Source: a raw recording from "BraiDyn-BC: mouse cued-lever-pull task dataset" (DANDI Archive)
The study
The collection links wide-field calcium imaging of mouse dorsal cortex to behaviour over 15 sessions in which 25 water-restricted, head-fixed mice learn to pull a lever with the right forelimb after a tone for water. The same mice were also imaged at rest and under anaesthesia during sensory stimulation.

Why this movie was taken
It is one resting-state recording of many, made after training day 1; nobody chose this clip, so it may be uneventful. Female VGluT1-Cre::Ai162 mouse, 109 days old, awake, satiated; no tones or rewards, lever free to pull. GCaMP6s in excitatory neurons reports population calcium activity through the intact skull, not single cells. Olfactory bulbs at top, visual cortex at bottom, left hemisphere on the left. Left: blue-excited fluorescence, fixed contrast. Right: blue minus violet dF/F (violet is the calcium-insensitive reference), against each pixel's 25th percentile in the clip, black -4.1%, white +19.9%; some blood-flow signal remains on vessels. Nine raw frames averaged per frame, about 0.3 s each, 0-59.4 s, so faster changes are blurred. Motion-corrected by the authors; no bleaching correction. Scale not recorded. Lever pulled at 50.6-50.9, 54.6, 55.1-55.5 and 58.9-59.4 s; lick contacts 50.6-50.9 s. Load-sensor body movement was also recorded.

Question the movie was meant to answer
How does activity across the dorsal cortex vary at rest, and how, if at all, does it relate to spontaneous movement?

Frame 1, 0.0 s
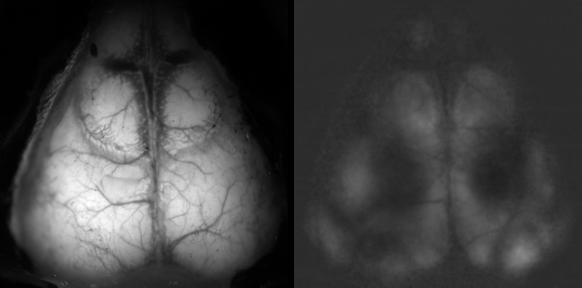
The dorsal cortex of an awake, head-fixed mouse is seen here through the intact skull, with frontal motor areas behind the olfactory bulbs, somatosensory cortex lateral and central, retrosplenial cortex along the midline and visual cortex at the back. VGluT1-positive excitatory neurons carry GCaMP6s, which brightens when spiking and synaptic input raise calcium. Each pixel pools many cell bodies and much neuropil, and the indicator's slow decay adds to the 0.3 s averaging. In other work, callosal, corticocortical and thalamic connections, together with arousal-related neuromodulation, coordinate such activity into patterns that are often mirrored across the midline, and spontaneous movement can recruit much of the cortex. This recording asks how those patterns vary at rest and around self-initiated movement.

At the start the cortex is modestly and unevenly active, with no global event. Frontal motor areas on both sides and the retrosplenial strips sit somewhat above baseline, as does lateral somatosensory cortex, more strongly on the left. Central somatosensory territory, probably limb and trunk, is near or slightly below baseline in both hemispheres. The strongest signal, roughly 7-8%, is in right posterolateral visual cortex and has only a weaker left counterpart, so bilateral symmetry is partial. No lever pull or lick is recorded now, but other body movement cannot be excluded.

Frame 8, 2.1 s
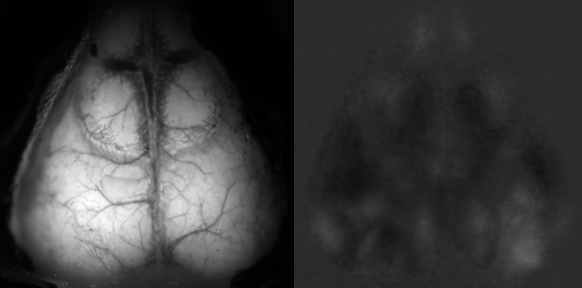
The frontal and midline networks are falling quiet while the right posterolateral visual cortex first wanes and then recovers, so these regions are not following one common rise and fall. Lateral frontal and left lateral somatosensory cortex lose signal first, within about 0.6 s. The medial frontal and retrosplenial strips hold on longer, then fade on both sides by about 1.5 s. By 2.1 s, medial frontal and lateral somatosensory cortex lie slightly below their baselines in both hemispheres. Excitatory drive has probably dropped there, with GCaMP6s unbinding calcium over several hundred milliseconds and smoothing the decline.

Right visual activity roughly halves by 0.6-0.9 s, then rises again and spreads forward around 1.2-1.8 s before weakening, with only faint left counterparts. This separate second rise suggests local recurrent or thalamic drive, perhaps visual input, though neither is measured. The matched frontal decline fits callosal or shared subcortical coupling. No pull or lick accompanies the shift; a change in arousal or posture remains possible.

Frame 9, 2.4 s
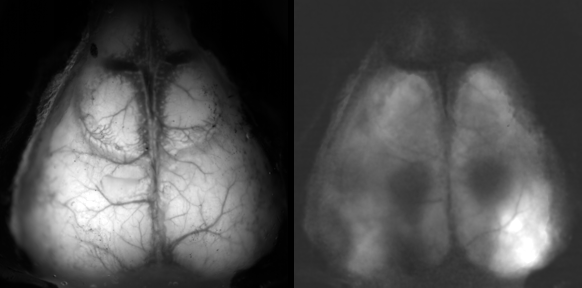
The dorsal cortex abruptly enters a widespread active state, ending the quiet period within a single 0.3 s sample. Excitatory neurons in frontal motor cortex and along the retrosplenial midline rise together on both sides, to roughly 5-8%, from at or below baseline. Right posterolateral visual cortex, already the most persistent site, surges to the display ceiling near 20%, and its left counterpart rises far less.

Two matched patches flanking the midline, probably trunk or hindlimb somatosensory cortex with adjoining parietal cortex, stay close to baseline. Their sparing, and the nearly unchanged olfactory bulbs, argue against a simple illumination change and suggest selective recruitment. Bilateral breadth this fast probably reflects shared thalamic or neuromodulatory drive with callosal coupling; the strong right visual bias suggests an added local or visual input. Spread from the right visual focus is possible, but the averaging hides any order. No pull or lick occurs, but the load sensor averages 1.1 over 2-4 s against 0.7 over the first 2 s, so a small postural or facial movement may be involved.

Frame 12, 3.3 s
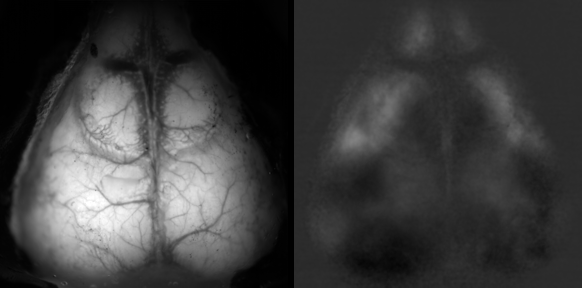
The widespread active state ends within about 0.6 s, leaving activity concentrated in matched anterolateral bands. Right visual cortex loses about 40% of its signal by 2.7 s and is near baseline by 3.3 s, while medial frontal and retrosplenial cortex are already quiet by 3.0 s. Excitatory neurons in anterolateral frontal cortex and adjoining lateral somatosensory cortex, probably orofacial or forelimb territory, also lose signal at first but then hold at about 4-5% on average, recovering to nearly 8% at the left band's caudal end. The olfactory bulbs also climb on both sides.

The motor-sensory bands therefore outlast a broad, visually biased event. Sniffing, whisking or jaw movement could engage the bulbs and face areas together; the load sensor is slightly raised over these 2 s (1.1), but no lick or pull is recorded. The previously spared paramedian patches return slightly above baseline as surrounding cortex falls. Left posterior visual cortex drops to about -3%, suggesting reduced excitation after the event, though incompletely removed blood-flow signal could deepen that dip.

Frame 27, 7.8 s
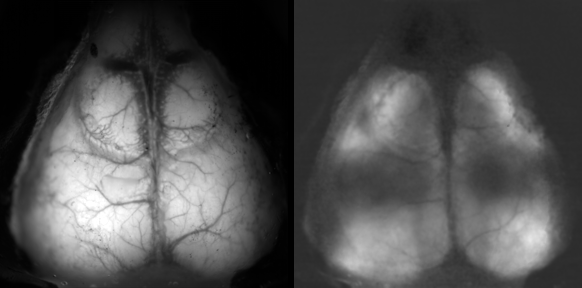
The dorsal cortex first falls silent, then rebuilds activity in stages until a second widespread event erupts. At 4.2-4.8 s most frontal, somatosensory and retrosplenial cortex sits at or below baseline, with faint activity left in posterior visual areas. Excitatory neurons in the anterolateral bands return first, at 5.1 s, and by 5.4 s lateral visual cortex fires on both sides, more strongly on the right (about 11% against 7%). The bands then strengthen and stay near 10% through 7.5 s, while visual activity shrinks to small paired foci and nearly disappears as the retrosplenial strips rise modestly. Frontal and visual networks therefore do not simply share one drive.

Within one sample, between 7.5 and 7.8 s, visual and retrosplenial cortex jump from near baseline, visual cortex reaching about 12-16%, while medial frontal cortex has only begun to rise (about 4%). Unlike at 2.4 s, left visual cortex joins strongly, favouring shared thalamic or neuromodulatory drive over a purely right-sided input. Central somatosensory cortex again lags, only slightly above baseline.

The olfactory bulbs are now below baseline while the bands are strong, weakening the earlier idea that sniffing engages both. No pull or lick is recorded and the load sensor stays near its resting level (0.7).

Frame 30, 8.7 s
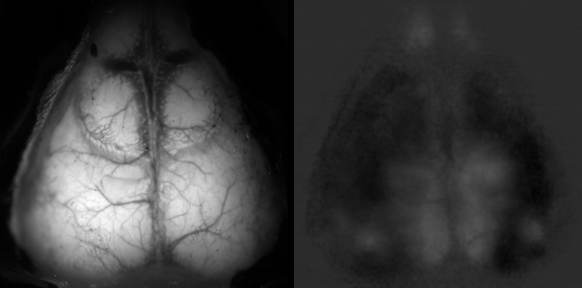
The second widespread event moves from visual and lateral areas toward the midline, then collapses within about 0.6 s. By 8.1 s the excitatory neurons of visual cortex have lost about half their signal, while medial frontal and retrosplenial cortex rise on both sides to roughly 8-9% and central somatosensory cortex catches up. Activity therefore peaks at different times across regions, fitting propagation through corticocortical pathways or staggered thalamic drive.

By 8.4 s frontal cortex is fading fast. At 8.7 s it lies below baseline, leaving weak activity (about 2-3%) in the retrosplenial strips, small paired lateral visual foci and the paramedian somatosensory patches, more strongly on the right. These patches lagged after the first event too, but the anterolateral bands now collapse, so their outlasting of the first event is not a fixed sequence.

Right lateral cortex falls to about -3%, probably reduced excitation, perhaps deepened by uncorrected blood flow. The olfactory bulbs rise as the bands fall, further separating the two. No pull or lick is recorded.

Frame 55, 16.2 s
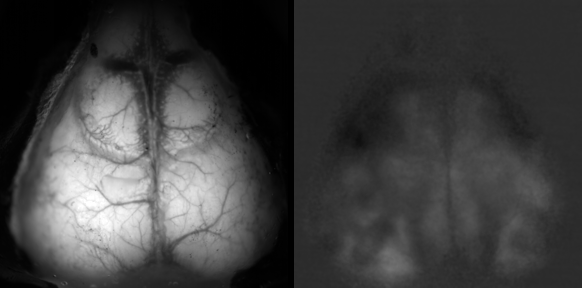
The cortex repeatedly separates into two partly opposed networks, the anterolateral motor-sensory bands and the posterior visual-retrosplenial territory, yet the two can also fire together. After a quiet gap at 9.0-9.3 s, a third widespread bilateral event ignites by 9.6 s and by 9.9 s is strongest in matched lateral somatosensory foci (roughly 11-13%), probably orofacial, with left frontal cortex also high and central somatosensory cortex again spared. Visual cortex collapses by 10.2 s, then re-fires only on the left at 10.5 s (about 6%, the right below baseline) and on both sides at 11.4 s, as frontal activity fades and partly returns.

At 12.6 s the balance reverses: the bands are strong while visual and retrosplenial cortex fall to the display floor, about -4% or lower. At 13.5 s visual cortex rejoins on both sides (about 6-8%) while the bands, medial frontal and lateral somatosensory cortex all peak near 6-7%, so the opposition is not fixed. The bands stay active through 15.0 s, when left visual cortex dips again, then drop below baseline by 16.2 s as posterior cortex recovers, to about 5-6% on the left. Shifting arousal or facial movement could favour one network over the other, but neither is shown. Delayed vasodilation may deepen the trough at 12.6 s, since vessels stand out there. The bulbs rise with the bands at 12.6 s but not at 15.0 s, so their link is inconsistent. No pull or lick is recorded, and the load sensor stays near rest (0.6-0.8).

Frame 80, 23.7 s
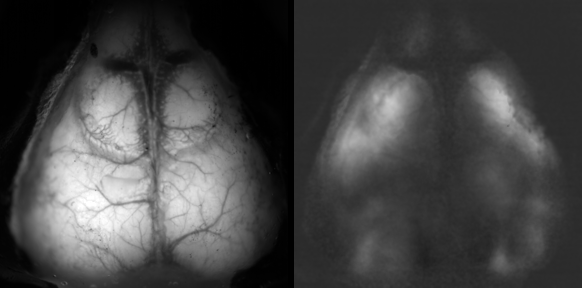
The frontal cortex shows that it holds at least two separable networks, which take turns in bilateral events. At 17.4 s excitatory neurons in paired medial frontal foci (roughly 9%) and lateral somatosensory foci (about 13%) are active together, with weaker retrosplenial strips and a right medial visual focus, while central somatosensory patches dip below baseline. In other mice, whisker motor and barrel cortex are connected and coactive, so this is possibly a whisking-related event, though no whisker data are shown.

Activity then becomes weaker and more diffuse, filling the spared central territory by 18.6-19.8 s. Visual cortex falls below baseline, first mainly on the right, then on both sides at 21.3 s, and partly recovers by 22.5 s. By 23.7 s the anterolateral bands dominate at about 14%, with medial frontal and retrosplenial cortex near baseline, favouring a different motor drive, perhaps orofacial. Paired posterior visual foci are active too, so the band-versus-posterior opposition is not strict. The bulbs rise modestly with the bands again. No pull or lick is recorded.

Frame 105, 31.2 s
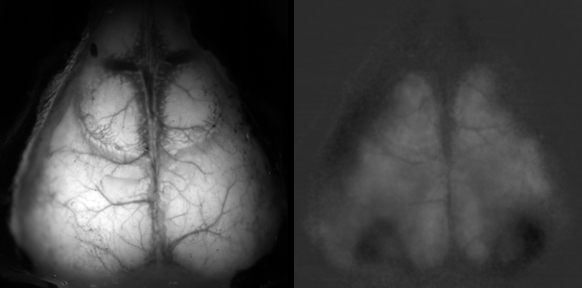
The retrosplenial cortex changes partners here, joining first visual and then medial frontal cortex, so my earlier "visual-retrosplenial" network is not a fixed unit. The anterolateral bands stay active through 24.9 s, then fade by 25.8 s as excitatory neurons in visual and retrosplenial cortex become active on both sides (about 6-9%) and lateral somatosensory cortex dips, more on the right. The bands flare again at 26.4-26.7 s while retrosplenial cortex is still active. Activity is diffuse by 27.6 s, and the bands return at 28.8 s while central somatosensory cortex falls.

By 30.0 s medial frontal cortex (roughly 9%), the bands and the retrosplenial strips are active together beside quiet visual cortex. In other mice these midline areas are reciprocally connected and often coactive, a plausible route here. By 31.2 s weaker activity extends into central somatosensory cortex, while the left band and paired visual patches lie below baseline. Reduced excitation probably contributes to the visual dips, but delayed vasodilation after the 26-28 s activity could deepen them.

The bulbs peak at 27.6 s with weak bands, again separating the two, and do so while the load sensor is raised (1.0 over 26-28 s against 0.6-0.7 on either side), which points to body movement or sniffing instead. No pull or lick is recorded.

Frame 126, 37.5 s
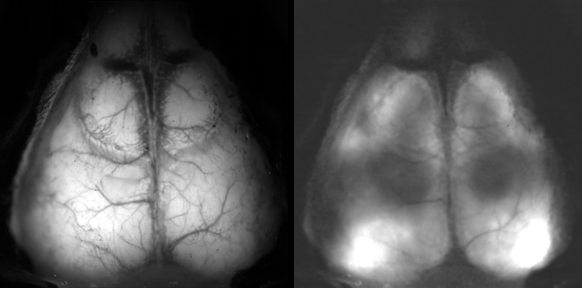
The dorsal cortex passes through a broad burst, a deep trough and a posterior burst, before visual cortex fires in large pulses that the frontal bands join late. At 31.8-32.1 s excitatory neurons rise across both hemispheres, frontal and visual cortex to about 8-9%, and central somatosensory cortex takes part at about 5%. By 33.3 s signal in most areas falls toward the display floor, sparing small left visual and right central somatosensory foci. The olfactory bulbs are active at that moment, which argues against dimmer illumination. Excitation is probably withdrawn, with uncorrected blood volume perhaps deepening the trough. At 33.6 s retrosplenial and visual cortex jump back within one sample, left visual most (about 10%), while the left anterolateral band stays near or below baseline; this burst is gone by 34.5 s. The load sensor averages 1.3 over 32-34 s against 0.6 before and after, so movement may contribute.

Visual cortex then rebuilds, on the right first at 34.8 s, and reaches the ceiling on both sides at 36.3 s with the bands almost quiet. It has fallen to 3-4% by 37.2 s, when the bands ignite (about 9-11%), and fires to the ceiling again with them at 37.5 s. Two visual pulses with the bands rising between them argue against a single posterior-to-frontal sweep and fit repeated, partly separate thalamic or corticocortical drives. The paramedian somatosensory patches reach 4-7% at 36.3 s but only about 3% at 37.5 s, again the weak spot in a widespread event. The load sensor stays at 0.6 through these pulses, so measured body movement does not explain them. No pull or lick is recorded.

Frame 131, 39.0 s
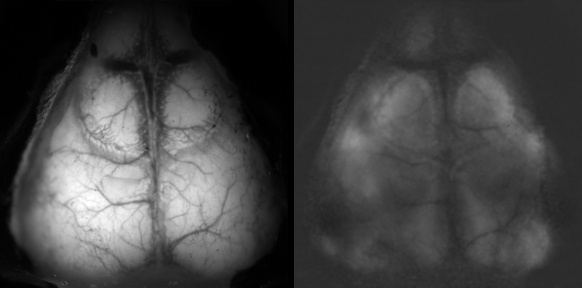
The widespread event repeats as a second bilateral pulse about 0.9 s after the first, now weighted toward the midline. After 37.5 s visual cortex and the anterolateral bands drop together, visual cortex losing at least half its signal by 38.1 s. At 38.4 s excitatory neurons reignite across both hemispheres within one sample. Medial frontal and retrosplenial cortex now exceed their first peak (roughly 11-14%), while visual cortex again reaches the ceiling on the right but recovers less on the left. The pulse starts from cortex that is still partly active (about 5-9% in frontal and visual areas at 38.1 s), and the abrupt return of frontal and posterior areas together suggests a repeated shared drive, thalamic or neuromodulatory, rather than spread from visual cortex.

By 39.0 s the midline has dropped to about 3%, leaving the bands, left lateral somatosensory cortex (up to 8-9%) and weaker right visual activity, much as the bands outlasted the event at 3.3 s. The paramedian patches reach about 5-6% with the second pulse, less than half the midline signal. Falls this fast are steep for GCaMP6s, so residual blood-flow signal could contribute. No pull or lick is recorded, and the load sensor stays at its resting level (0.6).

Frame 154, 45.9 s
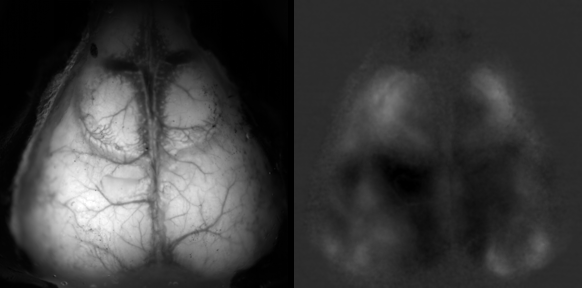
The dorsal cortex falls into another deep trough, then fires a mainly posterior event that leaves frontal cortex out. By 40.2 s frontal, retrosplenial and visual cortex sit at or near the display floor on both sides, while the paramedian somatosensory patches stay about 1-2% above baseline through 41.4 s. The trough follows the double pulse by 1-2 s, so delayed vasodilation probably deepens reduced excitation.

From 42.0 s visual cortex rises, coming close to the ceiling bilaterally by 42.6 s with moderate central somatosensory activity. The olfactory bulbs surge with it on both sides, by far their strongest rise so far, while the anterolateral bands are quiet. The load sensor averages 1.2 over 42-44 s against 0.5 over the preceding 2 s, so this event probably accompanies body movement, with arousal or sniffing as possible links, and the bulb-band link weakens further. Visual activity outlasts the central activity at 43.5 s, then largely fades by 44.7 s.

By 45.9 s the bands rise to about 5-7% as the paramedian patches sink, deepest on the left. These patches are better described as following their own, sometimes opposing, time course than as merely "spared". No pull or lick is recorded.

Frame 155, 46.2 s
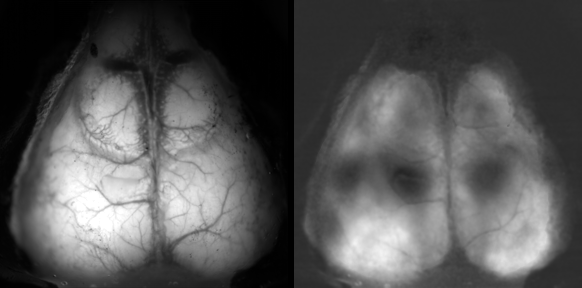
The dorsal cortex ignites into another widespread bilateral event within a single 0.3 s sample, and this time the whole frontal cortex takes part, unlike at 42.6 s. Excitatory neurons in visual cortex climb to roughly 14-18% on both sides, from weak paired foci at 45.9 s. The retrosplenial strips jump from below baseline to about 8-10% and medial frontal cortex to about 5%, while the anterolateral bands, already active, gain only a few percent. So abrupt a bilateral onset again favours shared thalamic or neuromodulatory drive, although spread faster than the averaging cannot be excluded.

The paramedian somatosensory patches stand out as islands near baseline, the left still slightly lower, with a further weak patch in left lateral somatosensory cortex. They do rise by a few percent from their trough, so they are weakly recruited here or pick up scattered light from active neighbours. The olfactory bulbs stay near baseline, separating them from this posterior activation, unlike at 42.6 s. No pull or lick is recorded, and the load sensor is at rest (0.6), so this event too arises without measured body movement.

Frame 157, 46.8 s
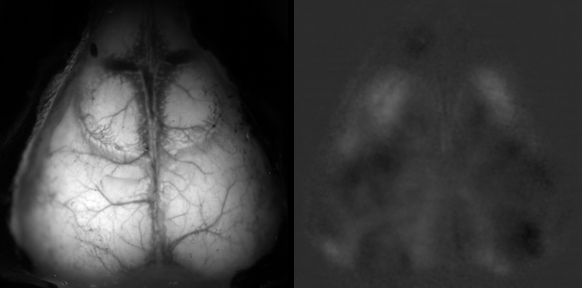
The widespread event collapses within about 0.6 s, leaving the anterolateral bands as the main active network. Excitatory neurons in visual cortex lose more than half their signal by 46.5 s and return close to baseline by 46.8 s, along with medial frontal and retrosplenial cortex. The bands fall too, but hold at roughly 2-4% on both sides, more on the left. Because they were active before the event, they probably have a separate motor-sensory drive that outlasts the shared pulse, rather than taking over from it.

The collapse is uneven within visual cortex: a right lateral focus already lags its neighbours at 46.5 s and dips to about -2%, while small paired posterolateral foci stay weakly active. The paramedian patches hardly change as their surroundings fall, so scattered light contributes little to them, and unlike at 8.1 s they do not catch up. Withdrawn excitation is the likely cause, though so steep a fall for GCaMP6s may include residual blood-flow signal. No pull or lick is recorded.

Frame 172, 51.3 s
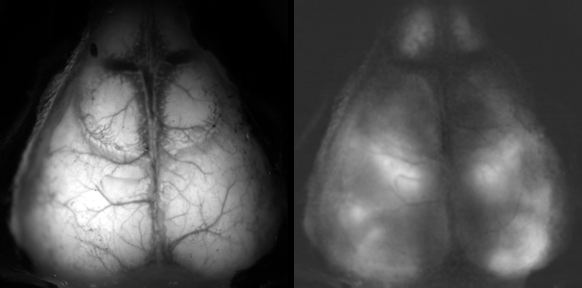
The paramedian somatosensory patches, weak relative to their surroundings in most widespread events so far, become the most active cortex around the first recorded lever pull and lick contacts (50.6-50.9 s). They rise to about 8% during the pull at 50.7 s and peak by 51.3 s at roughly 14-16% on the left and 12-13% on the right, from only weak activity at 50.4 s. This supports their limb and trunk identity: excitatory neurons there probably receive touch and proprioceptive input. In other mice, passively displacing a forelimb activates the opposite forelimb somatosensory cortex and extends into motor cortex [PMC10097678], so the bilateral pattern here suggests whole-body movement, not the right forelimb alone, and the load sensor agrees (1.9 over 50-52 s against 0.6 before). Right visual cortex and the olfactory bulbs also surge, while retrosplenial and medial frontal cortex rise only modestly. The anterolateral bands stay comparatively weak although licks are recorded, weakening their orofacial reading.

Beforehand, the bands peaked again at 47.1 s as lateral somatosensory and visual cortex fell to the display floor, most widely over the left hemisphere at 47.7 s; visual activity then returned, led by the right, and became weak and diffuse. No strong cortical build-up is evident by 50.4 s. Visible vessels and raised signal at the skull margin suggest that movement or blood-flow residue inflates the response.

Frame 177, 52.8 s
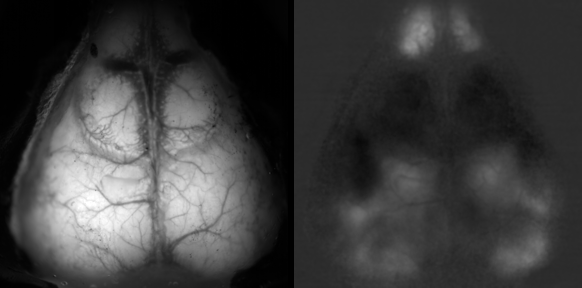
The response around the lever pull now drains from front to back, with limb-trunk somatosensory cortex outlasting motor cortex. The paramedian patches hold near their peak through 51.6 s, about 0.7 s after the pull and licks end, then decline smoothly to roughly 4-5% by 52.8 s. This is slower than the 0.6 s collapses of earlier events and fits GCaMP6s decay with perhaps some lingering sensory input; body movement itself is probably over, since the load sensor falls to its lowest value of the clip (0.4 over 52-54 s).

Frontal cortex drops below baseline on both sides by 52.2 s, and left lateral somatosensory cortex falls to about -2% by 52.8 s. Excitation has probably been withdrawn there, with delayed vasodilation after movement possibly deepening the dip. Lateral visual cortex stays moderately active on both sides.

The olfactory bulbs peak only at 51.9-52.5 s, on both sides, about 0.6-0.9 s after the patches, and remain strong as cortex quiets. They probably follow the movement bout with a delay, possibly through sniffing, which was not recorded. The raised skull-margin signal fades too, supporting some movement or blood-flow residue in the earlier peak.

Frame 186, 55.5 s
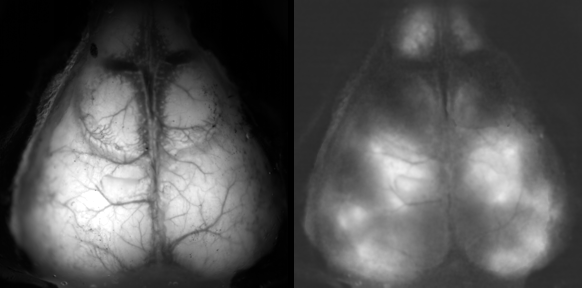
The limb-trunk somatosensory cortex fires again with a second bout of lever pulling, and no lick contact is recorded this time, so licking is not needed for the response. Beforehand, the paramedian patches finish decaying and sink below baseline by 54.0 s, with right visual cortex near the display floor and only weak anterolateral activity. At the brief 54.6 s pull the rise is faint and diffuse, the patches reaching only about 4%. Midline vessels brighten with it, so movement or blood-volume residue contributes there. The patches keep climbing to about 9% at 54.9 s, before the longer pull starts at 55.1 s, and by 55.2-55.5 s they reach about 16-18% on both sides.

This repetition strengthens a sensory-feedback reading, and the near symmetry again suggests bilateral limb or postural movement. The climb between the two pulls, with the strongest load-sensor reading of the clip (3.2 over 54-56 s), suggests that body movement as a whole, not lever contact, drives the patches. Posterolateral visual cortex joins, medial frontal cortex rises modestly, and left lateral somatosensory cortex stays weaker than the patches, as after the first pull. The olfactory bulbs fade by 54.0 s and surge again, so movement-linked sniffing or arousal probably recruits them. The skull-margin signal also returns, inflating amplitudes.

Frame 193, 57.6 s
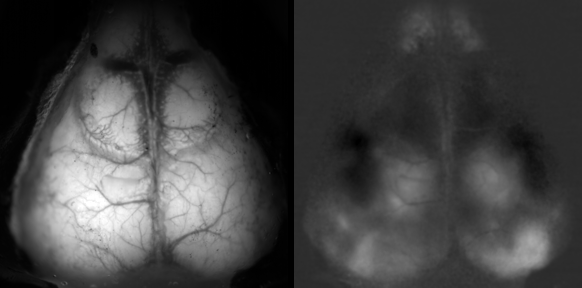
The limb-trunk somatosensory response decays once the pull ends, while visual cortex re-engages. The paramedian patches are still strong at 55.8 s, then fall to about 6% by 56.7 s and level off there until 57.3 s, a plateau not seen after the first pull. Their anterolateral parts, probably forelimb territory, fade most, leaving compact medial cores, probably hindlimb or trunk. Lingering postural input probably sustains these, since the load sensor stays raised (1.6 over 56-58 s), whereas it had fallen to 0.4 after the first pull; slow GCaMP6s decay contributes.

Inactivation again begins in front: lateral frontal cortex dips on both sides by 56.1-56.4 s, then lateral somatosensory cortex by 57.0 s, reaching about -3% by 57.6 s. Withdrawn excitation is likely. Midline and transverse vessels now stand out, so delayed blood-volume change may deepen these dips.

Posterolateral visual cortex weakens, then rebounds on both sides at 56.7-57.0 s. The right stays strongest as the left fades, so visual activity is separable from limb feedback, although movement continues. The olfactory bulbs drop sharply by 57.0 s, sooner than after the first pull, so their activity is not time-locked to pulling.

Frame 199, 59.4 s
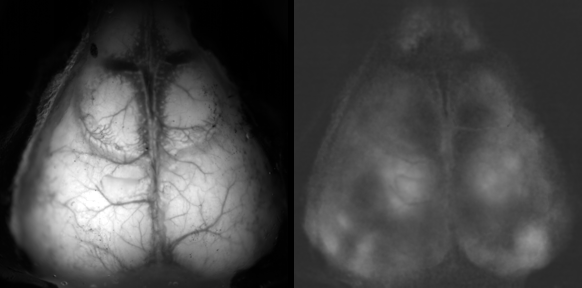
The motor-sensory network fires ahead of the third lever pull, and the limb-trunk somatosensory cortex follows around pull onset. Excitatory neurons in the anterolateral bands start rising on both sides by 57.9 s and peak near 8-9% at 58.2-58.5 s, before the recorded pull (58.9-59.4 s). They fade during the pull, as the paramedian patches, flat at about 4% through 58.5 s, turn upward by 58.8 s and climb to roughly 8% by 59.4 s.

This order fits motor preparation followed by sensory feedback, but the bands often rose without a pull and were weak before the second bout, so they do not predict pulling. A facial or postural movement could drive them, since the load sensor is still above rest (1.3 from 58 s on). The patches have now risen around all the longer pulls, less strongly here, though the clip ends mid-pull.

Lateral somatosensory cortex recovers from its trough, while medial frontal cortex rises only slightly. Visual cortex weakens, then re-engages posterolaterally, more strongly on the right. The olfactory bulbs dip as the bands peak and recover only at 59.4 s, again separating the two.

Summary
The awake mouse's dorsal cortex never settles into one resting state. Excitatory neurons, reported by GCaMP6s, work in several largely bilateral networks: anterolateral motor-sensory bands, medial frontal and retrosplenial cortex, visual cortex, and paramedian somatosensory patches, probably limb and trunk. These combine into brief widespread events (2.4, 7.8, 9.6-9.9, 13.5, 31.8, 37.5-38.4 and 46.2 s), some igniting within 0.3 s. Shared thalamic or neuromodulatory drive with callosal coupling is a likely cause, though not measured. Some events collapse within about 0.6 s, and deep troughs follow at 33.3 and 40.2 s, perhaps deepened by blood volume. Between events the networks change partners: the bands rise while visual cortex falls at 12.6 s, visual cortex fires with the bands nearly quiet at 36.3 s, and without frontal cortex at 42.6 s. The paramedian patches are recruited less than their surroundings in most widespread events, then dominate around lever pulling at 51.3 and 55.5 s and rise again, more weakly, at 59.4 s.

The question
The movie answers this partly. It clearly shows that resting activity varies through changing regional combinations: visual cortex and the bands light up around weak paramedian patches at 37.5 s, whereas weak midline and paramedian activity remains at 8.7 s as frontal and lateral cortex fall silent. Measured body movement is not required for widespread events: those at 7.8, 37.5-38.4 and 46.2 s occur with the load sensor near its resting 0.6-0.7. Movement instead goes with a different pattern. The paramedian patches rise strongly when the load sensor reaches 1.9 and 3.2 (50-52 and 54-56 s), keep rising between two pulls at 54.9 s, and rise less at 59.4 s. Three bouts, all late, cannot establish a rule alone, but in three other clips, two from this mouse on other days, the same patches follow the load sensor closely (rank correlation about 0.7-0.9). Weaker patch activity also occurs without movement, and movement or blood-flow residue may inflate the responses.

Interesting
1. Paramedian somatosensory cortex is the weak spot of the 37.5 s event yet leads at 51.3 s. Internally generated events may largely bypass limb-trunk cortex unless sensory input arrives. I am fairly confident in the pattern, less in the cause. Map the patches by limb stimulation, then align many events to load-sensor movement or block peripheral input.

2. The olfactory bulbs follow body movement better than any one cortical network: their surges near 3.6, 27.6, 33.0, 42.6, 52 and 56 s all fall in or just after 2 s periods of raised load (1.0 or more), most of them without a pull. The weak response after 58 s is an exception. Sniffing or arousal could link the two. Confidence is moderate, since movement residue may contribute. Record respiration and pupil size, and check the violet channel.

3. The largest events ignite in one sample and fade within about 0.6 s while the body is still. They may be normal internally timed activity, but some GCaMP6 mouse lines show brief, bilateral, interictal-like flashes above 10%, mostly anterolateral and usually absent from visual cortex [PMC5604087]. The strong visual share and changing pattern here argue against that, and neither can be settled at 0.3 s. Confidence is low. Examine the raw unaveraged frames, add field-potential recording and compare another reporter line.

